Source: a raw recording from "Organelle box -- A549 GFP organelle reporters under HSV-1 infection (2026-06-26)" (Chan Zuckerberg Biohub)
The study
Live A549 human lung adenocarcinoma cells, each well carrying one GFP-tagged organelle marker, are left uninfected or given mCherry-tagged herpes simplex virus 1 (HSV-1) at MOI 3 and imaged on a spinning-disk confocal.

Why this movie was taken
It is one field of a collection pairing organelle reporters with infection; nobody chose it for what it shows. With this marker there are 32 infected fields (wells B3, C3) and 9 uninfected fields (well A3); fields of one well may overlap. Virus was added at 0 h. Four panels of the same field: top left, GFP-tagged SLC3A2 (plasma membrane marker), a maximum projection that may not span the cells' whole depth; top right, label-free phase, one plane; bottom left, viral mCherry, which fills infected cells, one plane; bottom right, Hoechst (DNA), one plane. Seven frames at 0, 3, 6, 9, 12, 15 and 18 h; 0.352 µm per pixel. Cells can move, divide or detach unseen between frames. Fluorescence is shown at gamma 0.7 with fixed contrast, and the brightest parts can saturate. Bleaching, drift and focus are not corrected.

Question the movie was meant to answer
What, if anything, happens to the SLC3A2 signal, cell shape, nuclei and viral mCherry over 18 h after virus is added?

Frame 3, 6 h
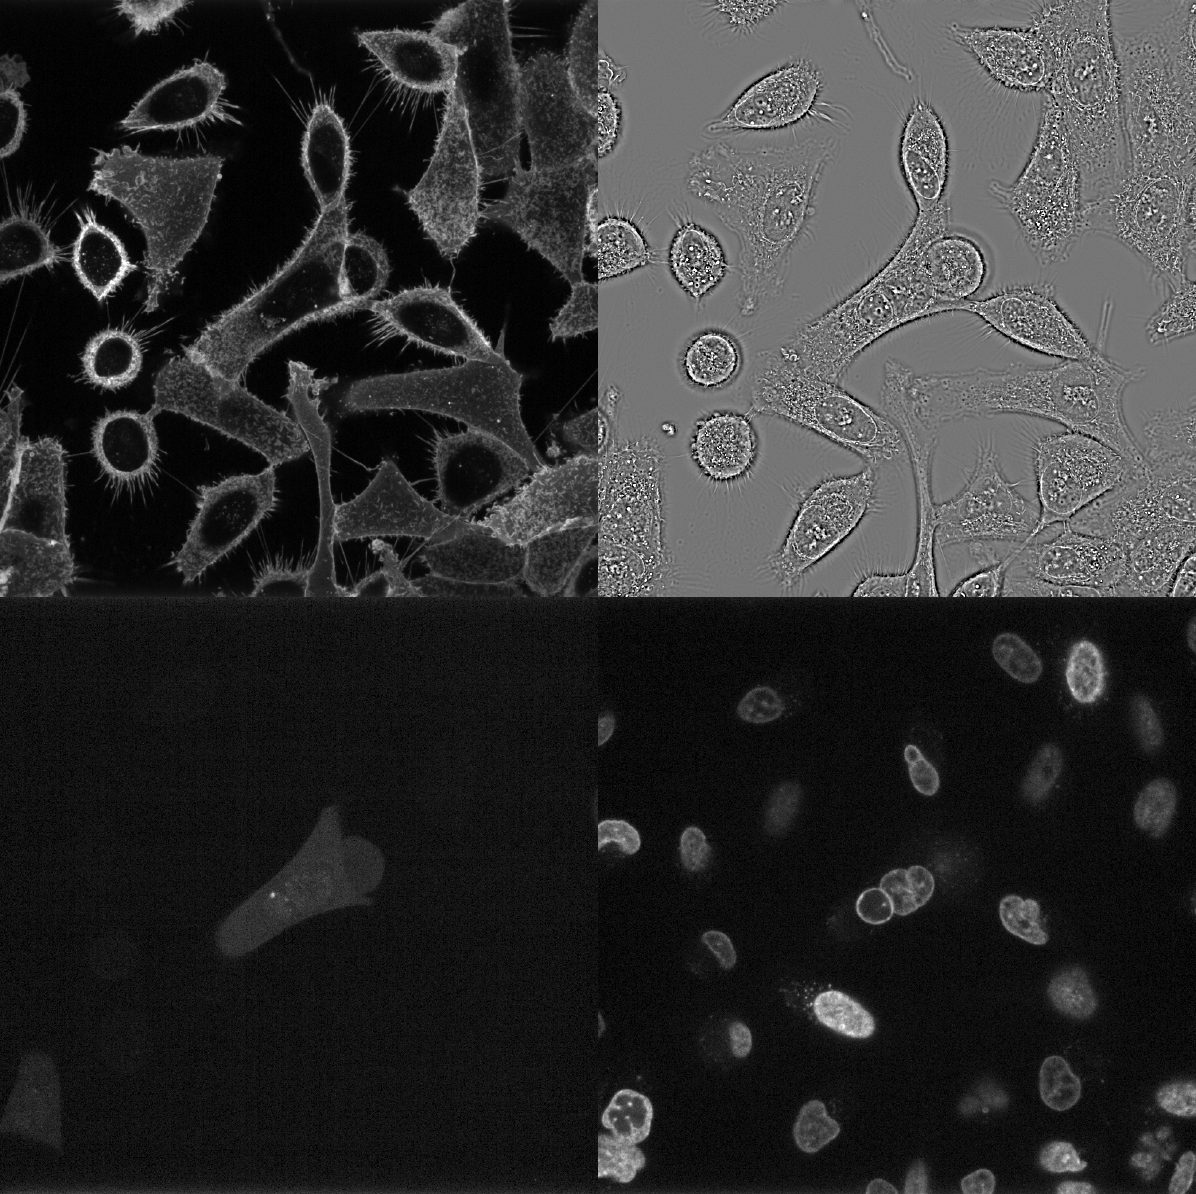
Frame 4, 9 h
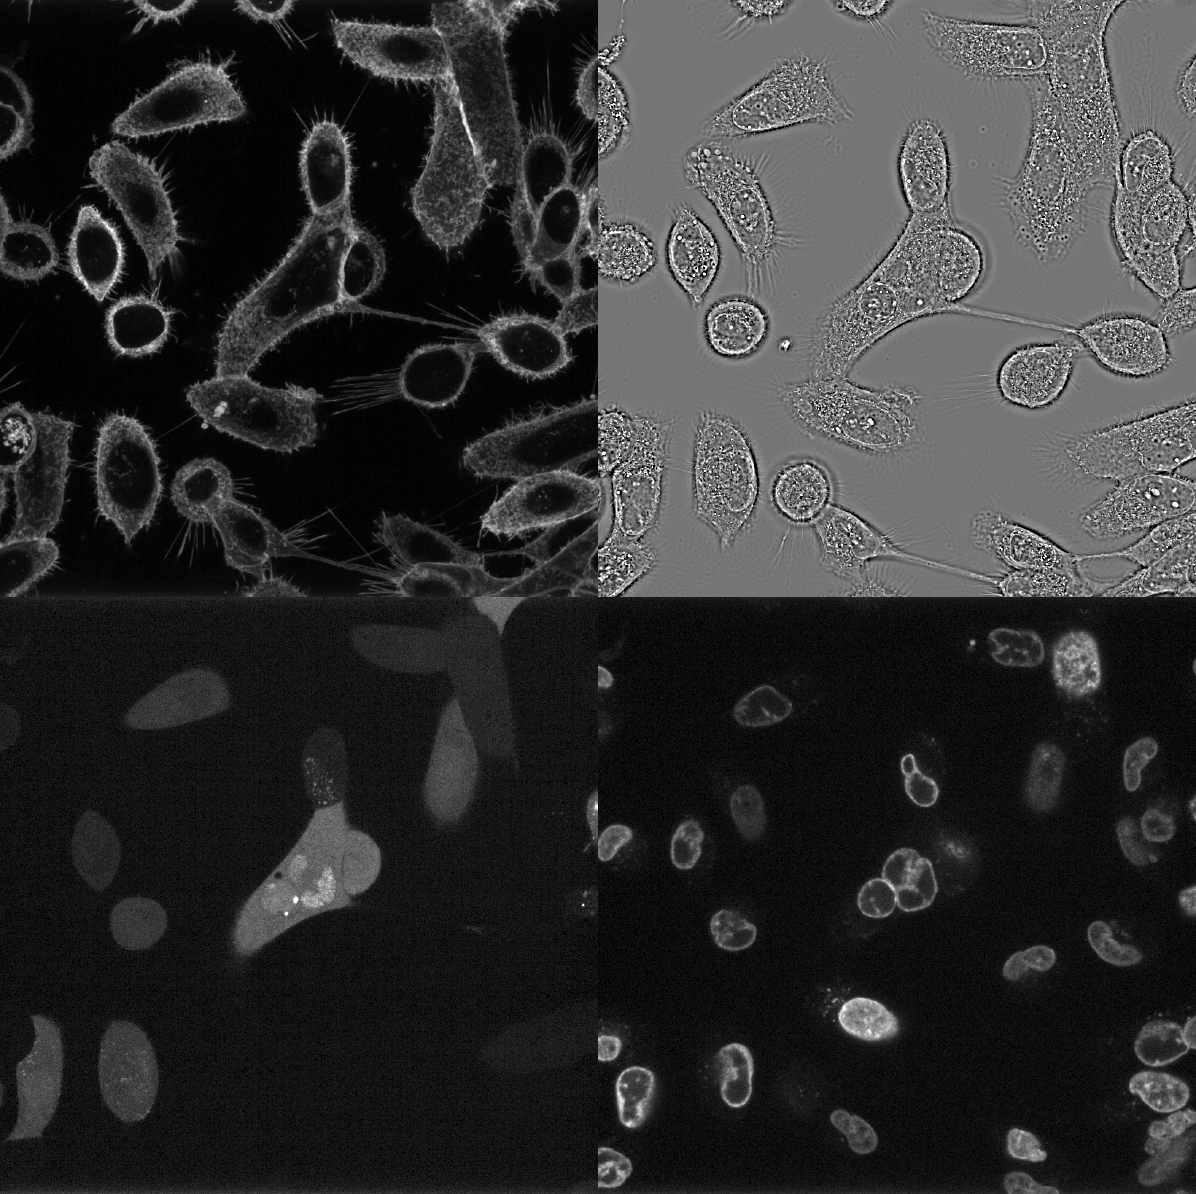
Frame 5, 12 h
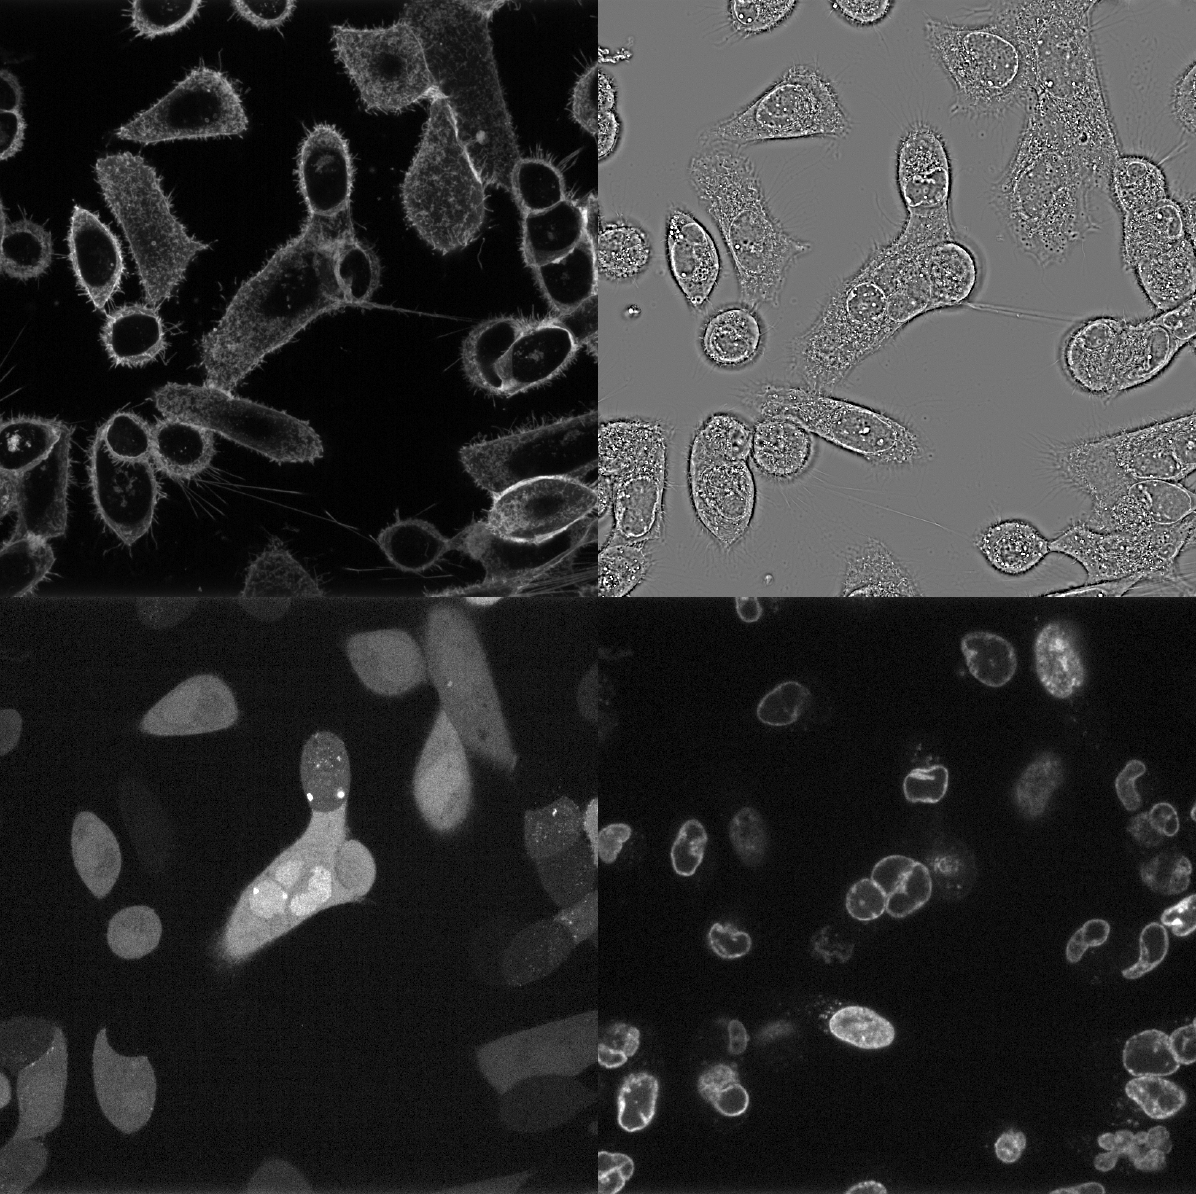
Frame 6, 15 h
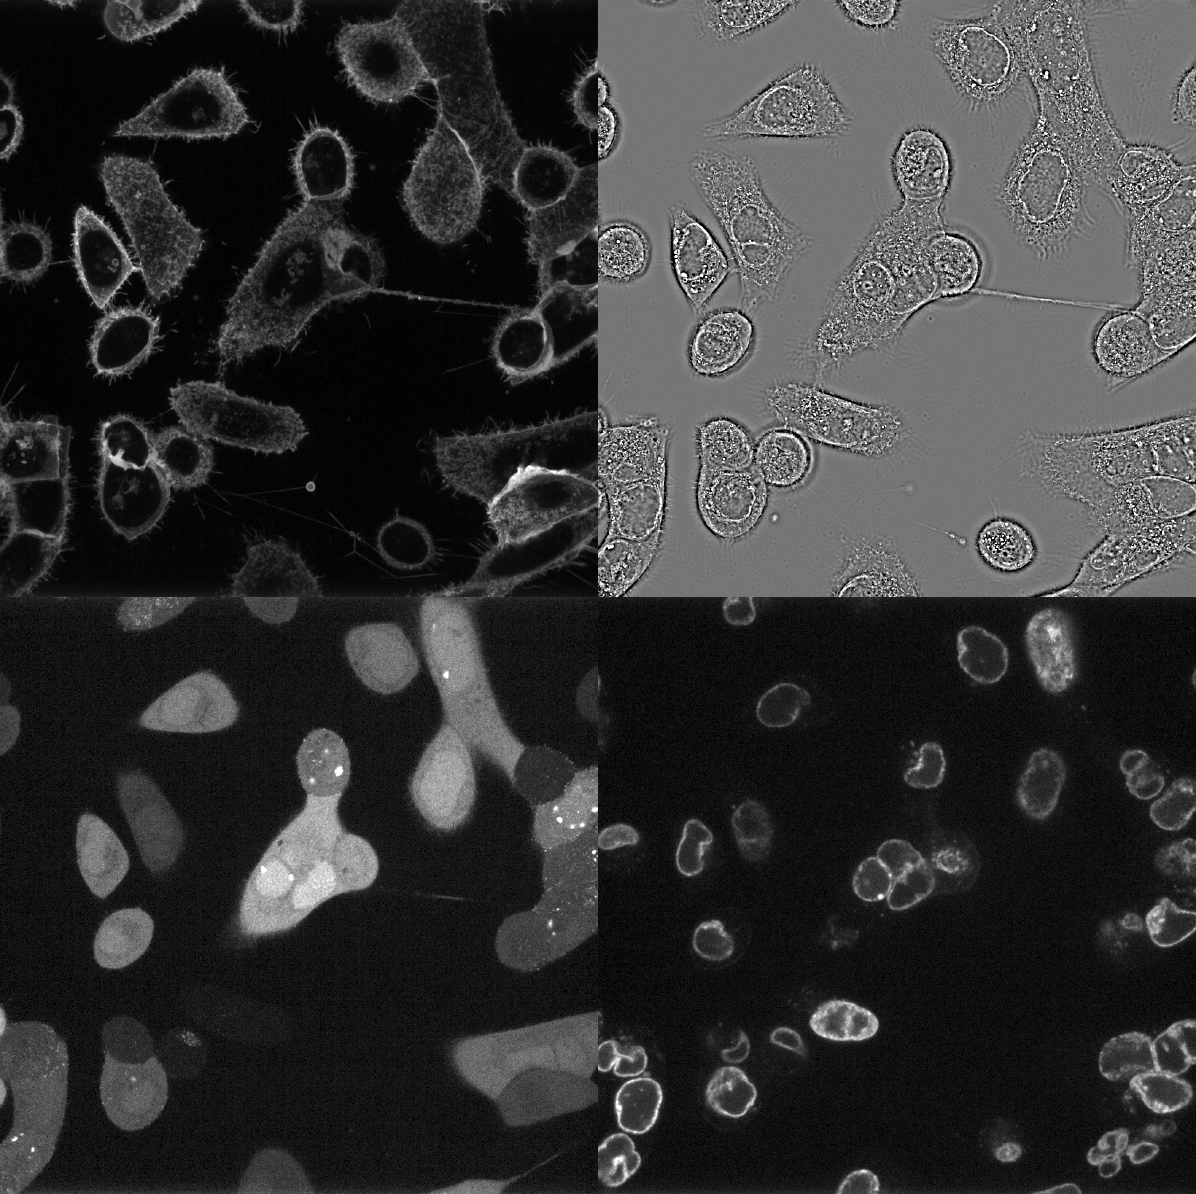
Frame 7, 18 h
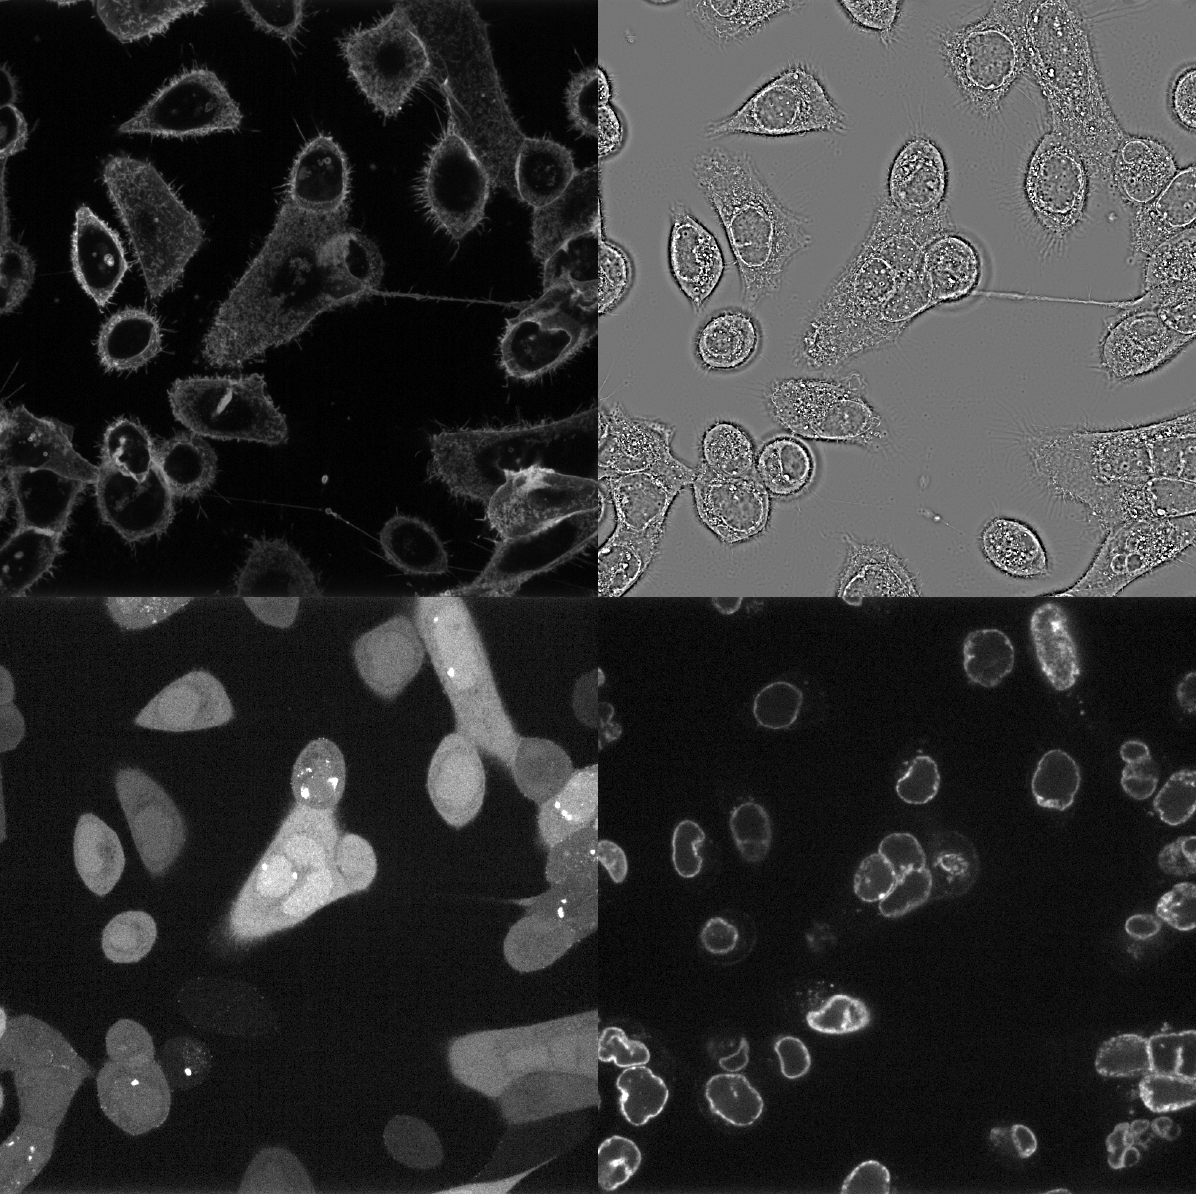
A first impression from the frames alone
SLC3A2 gathers into internal patches over or beside remodelled nuclei. Seen: internal SLC3A2 patches become prominent at 15-18 h over or next to nuclei in flat as well as rounded cells, while the surface stays outlined. Per the summary, such patches recur in other infected fields and are not evident in uninfected ones. Known: other work reports HSV-1 recruiting CD98hc to the nuclear membrane to aid egress (PMC8146395, cited in the summary). Inference: the patches could be nuclear-envelope pools, endosomes or surface folds. No complete nuclear rim is seen, so the nuclear link is low confidence.

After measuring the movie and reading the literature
Surface protein gathers inside some herpes-infected cells
In 11 of 12 hand-picked herpes-infected lung cells, a protein that marks the cell surface gained blobs and small rings inside the cell over hours, with no sign of wrapping the nucleus, but whether the virus causes this could not be tested because non-dividing healthy cells almost always hide their interior.

The test that would settle whether infection causes this could not be run. Uninfected interphase cells almost always keep their roof membrane in the projection, hiding the interior. Of nine open control windows, seven are mitotic by Hoechst, so no fair control comparison exists in these movies.

What is seen: SLC3A2 (CD98hc) outlines infected cells, and as cells round up the projection often excludes the roof. In the branched, multinucleate cell, puncta at 6-9 h become bunches of ring-like structures at 15-18 h. The bright wedge beside it is most likely overlapping surface where a rounded cell abuts it, and the right-hand looped patch is continuous with a cell-cell border. These two should not count as relocation.

Twelve hand-picked infected cells from three fields and two wells, already open at 6-9 h, were followed. Eleven of twelve gained internal patch area by 15 h and by 18 h; the median fraction went from 0.057 to 0.197 and 0.123. Across five thresholds, 10-11 of 12 rose. Unveiling alone does not readily explain filling of a window that was open and nearly empty.

Results against: one cell never gained patches; peak brightness rose in only 8-9 of 12 (p=0.06). In 8-9 of 12, patches were lower at 18 h than at 15 h, so the gain is partly transient or focus-dependent. Window area grew. Two of seven open infected cells at 3 h already had patches, and two open mitotic controls held bright ones. The rim dimmed in 12 of 12, but bleaching and focus are uncorrected, so surface loss is not established.

The nuclear reading fails in these cells. Patches are inside, at and outside the Hoechst outline roughly as area predicts. Rotating the patches gives an edge share no lower than chance allows (0.223 vs 0.182, p=0.11; 0.248 vs 0.215, p=0.26), and no rim is seen. A weak rim could be missed. GFP is a projection and Hoechst one plane, so overlap is not colocalisation, and the projection itself could create or remove apparent internal signal by including different depths at different times.

Nearest known work opened is a review placing CD98hc at the nuclear membrane in HSV-1 infection. Endosomes and lysosomes are known to gather near the nucleus, juxtanuclear vesicles to increase, and a viral glycoprotein to be retrieved from the surface. SLC3A2 joining this remodelled membrane is inference. Full z-stacks with endosome, TGN and lamin markers, surface-pulse labelling, and rounded uninfected interphase cells would decide.

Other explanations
1) Visibility or focal level: the slab loses the roof or moves to a level with ordinary internal pools, ~28%. For: controls are mostly roofed; of 9 open controls, A3_7 6 h (second cell) and A3_1 15 h, both mitotic, hold bright patches, and window area grows in infected cells; the multinucleate A3_4 cell shows speckles at 15-18 h. Against: several infected cells open and nearly empty at 6 h fill later. Without z it cannot be excluded.
2) Surface folds, invaginations or overlap as the whole account, ~12%. Likely for the bright wedge and looped patch, possible for large round globules; less likely for detached ring clusters.
3) Nuclear-envelope recruitment of CD98hc as the whole account, ~4%. For: published (PMC8146395); edge fraction slightly above null. Against: difference not beyond chance (p=0.11, 0.26), no rim. A weak rim is not excluded.
4) Bleed-through or saturation, ~1%: correlations near zero or negative (one cell +0.19), negligible saturation.

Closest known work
Nearest: PMC8146395 (CD98 passages opened): review stating CD98hc and β1 integrin are recruited to the nuclear membrane in HSV-1 infection. Same protein and virus; different place. Primary paper not found open.
PMC7948757 (opened in part): early endosomes and lysosomes gather near the nucleus during HSV-1 infection of fibroblasts, then spread as Golgi/TGN fragments. Same general behaviour; SLC3A2 not in the passages read.
PMC9262197 (opened in part): juxtanuclear vesicles increase, but their mean width decreases, unlike the coarse rings here; cargo unidentified.
PMC11265375 (opened in part): viral gE is retrieved from the plasma membrane to a perinuclear assembly compartment in neuronal cells. Viral, not host, cargo.
PMC7539533 (searched for SLC3A2/CD98/SLC7A, no match).
Left as possibly new: only that live SLC3A2-GFP sits in ring-like internal clusters in infected A549 cells.

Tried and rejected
Automatic dark-window detection (a check returned nothing): rejected, since in controls it mostly caught gaps and dim roofed cells. Control windows by hand: 9 in a check. One mask (A3_4 18 h) leaked onto a neighbour and its 0.51 is unusable; the A3_7 3 h daughter value (0.31) comes from a small mask touching the rim. The remaining 7 gave 0.016-0.147, except 0.446 in A3_7 6 h second cell (base+25). These overlap the infected values, but 6 of those 7 are mitotic and bases are higher, so this is no fair test for or against. Several 3 h infected masks are cut straight at the crop edge or an adjoining membrane, so their fractions are rough. The earlier comparison of whole-cell brightness at 18 h (controls 106-164, infected 52-71) is not evidence of surface loss, because controls are roofed and infected cells open. Edge enrichment and mCherry overlap tested, not found. A3_0, A3_2, A3_6 and C3_0 not opened (limit of five).

